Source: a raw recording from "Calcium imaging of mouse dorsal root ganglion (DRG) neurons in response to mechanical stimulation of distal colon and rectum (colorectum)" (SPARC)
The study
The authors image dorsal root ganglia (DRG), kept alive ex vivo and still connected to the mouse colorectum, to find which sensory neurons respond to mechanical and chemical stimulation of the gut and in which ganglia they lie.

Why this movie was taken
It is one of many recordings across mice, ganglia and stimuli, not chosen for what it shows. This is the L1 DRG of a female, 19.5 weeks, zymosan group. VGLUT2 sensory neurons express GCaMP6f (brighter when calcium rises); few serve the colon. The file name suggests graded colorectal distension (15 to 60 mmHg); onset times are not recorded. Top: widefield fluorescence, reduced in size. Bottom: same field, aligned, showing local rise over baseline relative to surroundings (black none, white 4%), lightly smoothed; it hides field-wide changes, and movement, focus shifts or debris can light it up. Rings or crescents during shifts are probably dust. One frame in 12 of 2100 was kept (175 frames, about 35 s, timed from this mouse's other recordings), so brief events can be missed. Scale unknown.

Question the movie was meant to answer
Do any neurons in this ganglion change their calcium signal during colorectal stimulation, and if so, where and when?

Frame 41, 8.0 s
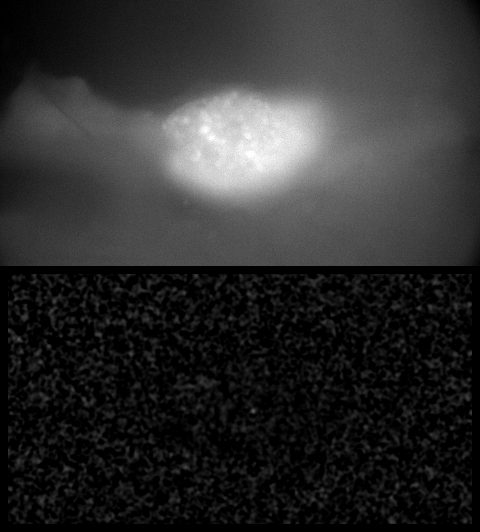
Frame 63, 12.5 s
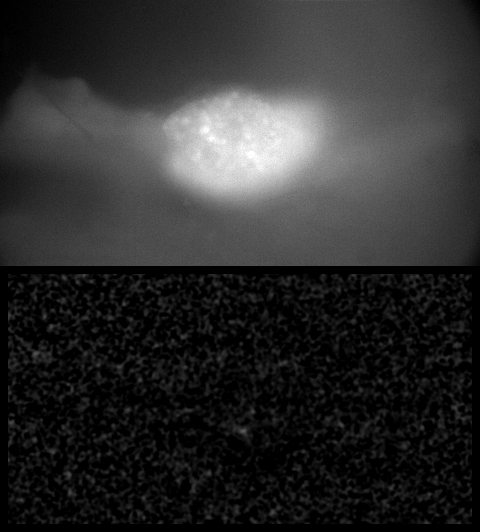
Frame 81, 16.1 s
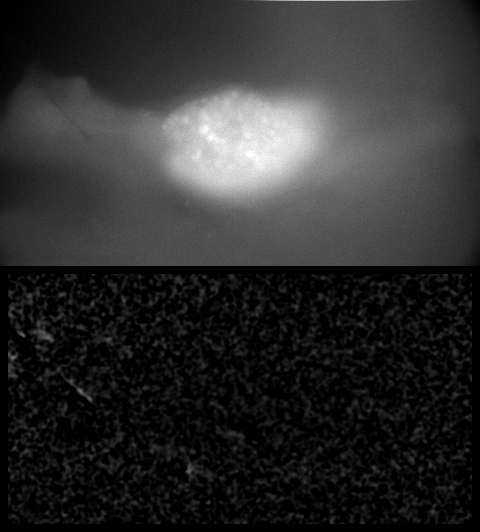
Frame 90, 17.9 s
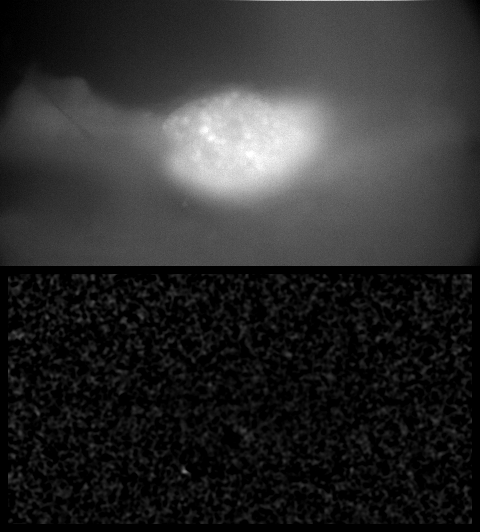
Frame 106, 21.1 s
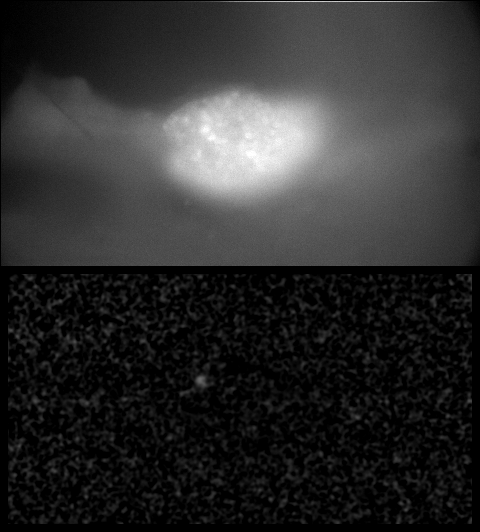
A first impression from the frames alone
The central neuron's apparently spontaneous bursts may be on and off responses to four evenly spaced distension steps, the first two too weak to move the ganglion. Seen: the ganglion is displaced at about 19.6 s and 26.0 s, so onsets are about 6.4 s apart, and each hold lasts about 4.7 to 5 s. Inference: stepping back by the same interval predicts two earlier onsets near 6.8 and 13.2 s and releases near 11.5 and 18 s. The central soma's transients begin at about 6.6 and 13.1 s, and others peak at 11.5 and 18.2 s. The visible steps have transients at 19.7, 26.1 to 26.3 and, on release, 31.0 s. So seven of eight real or predicted transitions have a transient close by; only the 24.3 s release has none. Four steps would suit the graded range (15 to 60 mmHg) in the background. This revises the notes, which called most of this firing unexplained. A cell that signals pressure change more than held pressure would be a rapidly adapting afferent. Against it: the pattern was found after the fact, the cell fires often enough for some chance matches, and transients near 4.8, 10.1 and 14.4 s do not fit.

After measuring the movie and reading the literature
Busy gut-ganglion cell may mark stretch onsets
One irregularly firing nerve cell in a mouse ganglion brightened at the start of 4 of 4 inferred gut-stretching steps in this recording and, more weakly, 3 of 4 in a second one, while no reliable response to the end of the steps was found.

Not testable here: there is no pressure or valve log, and only one frame in 12. Against the claim: release responses failed, and a second recording supports onset responses only partly.

The first reader proposed that a busy neuron in this L1 ganglion flashes when each of four distension steps starts and ends. The four steps are well supported. The laboratory used 15, 30, 45 and 60 mmHg in 5-s steps. In this motion-corrected file the last two show as edge fill; the first two leave sub-pixel movements whose releases fall near the predicted times. T12 of another mouse shows all four displacements, and L1 of a third shows steps 2-4. Thus the early steps do move the ganglion slightly; their onsets here are still extrapolated.

The flashes are real soma signals, mostly compact and above about fifty other spots. In the main movie all 4 of 4 onsets have a rise (p 0.021), and 3 of 4 releases (p 0.12), but the pattern was found in that same trace. In the second distension movie, after correcting a 4.3 px offset, 3 of 4 onsets have a small positive step; the first is negative, amid ongoing firing. A stricter rise detector gives 2 of 4 (p 0.23) and 0 of 4 releases. The mean over all four onsets there is borderline (p 0.06); leaving out step 1 gives p 0.02 but is a choice made afterwards. All eight onsets together give p 0.001-0.008 across analysis windows, and the four timed directly by visible shifts p 0.026-0.064.

Two results counsel caution. The same schedule laid over a shear movie, where it means nothing, gives rises of up to 0.011, as large as those in the second distension movie, though its mean is not significant (p 0.14). And much firing is off schedule: from the first frame and at 21.7 s in the second distension movie, and in long bouts during one shear movie. Responses do not grow with pressure.

The best account, at about 55%, is an irregularly bursting neuron that is also briefly excited as distension begins; spontaneous bursting with chance matches is close behind. Movement artefact is unlikely, since control spots are flat and the result survives without our registration. Tugging on the ganglion is untested. That the cell serves the colon, and that it adapts rapidly, are inferences.

The nearest known result is rapidly adapting distension firing in splanchnic mesenteric afferents. What might be new is one cell combining this with ongoing bursts; it needs the valve log, all 2100 frames and repeats.

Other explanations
1) Spontaneous bursting with chance matches (about 35%). For: fires from time 0 in Lyr1_2d, with off-schedule flashes at 7 and 21.7 s; long bouts in Lyr2 shear to 31.4 s, long after the movement at about 7-12 s; shear control values as above; lag correlation of the soma between distension movies is flat, with no distinct 0.9 s peak. Against: joint onset test.
2) Movement or focus artefact (about 5%). For: 18.3 and 19.9 s are weak spots and real movement is present. Against: control spots flat; the largest responses fall at the steps with the least movement; similar without registration.
3) Tugging on the ganglion or nerve rather than gut pressure (about 5%). Not tested; weakest movements have the largest responses.
4) A true ON-OFF phasic mechanoreceptor, as proposed (about 10%, counted within the main 55%). For: main rises near 11.3, 18.1 and 30.6-31 s. Against: nothing at 24.3 s, 0 of 4 in Lyr1_2d.

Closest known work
NEAREST: PMC6288476 (opened), review: splanchnic mesenteric afferents 'often show rapidly adapting distension-evoked firing', thresholds in the noxious range. Same: brief distension response in a splanchnic-level pathway (L1). Differs: single-fibre recordings, high threshold; this cell already fires at the inferred first step. Left as new: at most one GCaMP-imaged example that mixes ongoing bursts with possible onset responses.
PMC6513768 (opened): same laboratory, GCaMP6f, L5-S1, same 4 x 5-s steps and threshold classes. No on/off classes in the passages read.
PMC7991386 (opened): same method, includes L1; same difference.
PMC11017743 (opened): spontaneous calcium transients in L4 DRG neurons in inflammatory pain. Differs: in vivo, somatic inflammation.
PMC3791392 (opened): stretch-activated colon afferent endings; passage search only.

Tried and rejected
A fixed soma region in Lyr1_2d gave no match (0 of 8); registration showed a 4.3 px offset and the test was repeated there: by the rise detector still only 2 of 8 transitions (chance 1.97). Off responses failed in both movies. Moving the schedule by 0.2 s lifts Lyr1_2d to p 0.15 and by 0.4 s lifts main to p 0.08-0.11, so the match needs accurate timing. Whole-field principal components were dominated by a bright top row and redone without it; dust shows steps 3 and 4 but not step 1. Checks stopped partly on code errors.
DATA HANDLING. The bottom panel is smoothed, so tests used the top panel. That panel is reduced in size and 8-bit, with one frame in 12 kept (0.2 s), so latencies below about 0.2 s and brief spikes are lost and some off responses could be missed. Already-corrected motion could alter small signals at shifts, but flat control spots and the unregistered result argue that it did not make the onset matches.

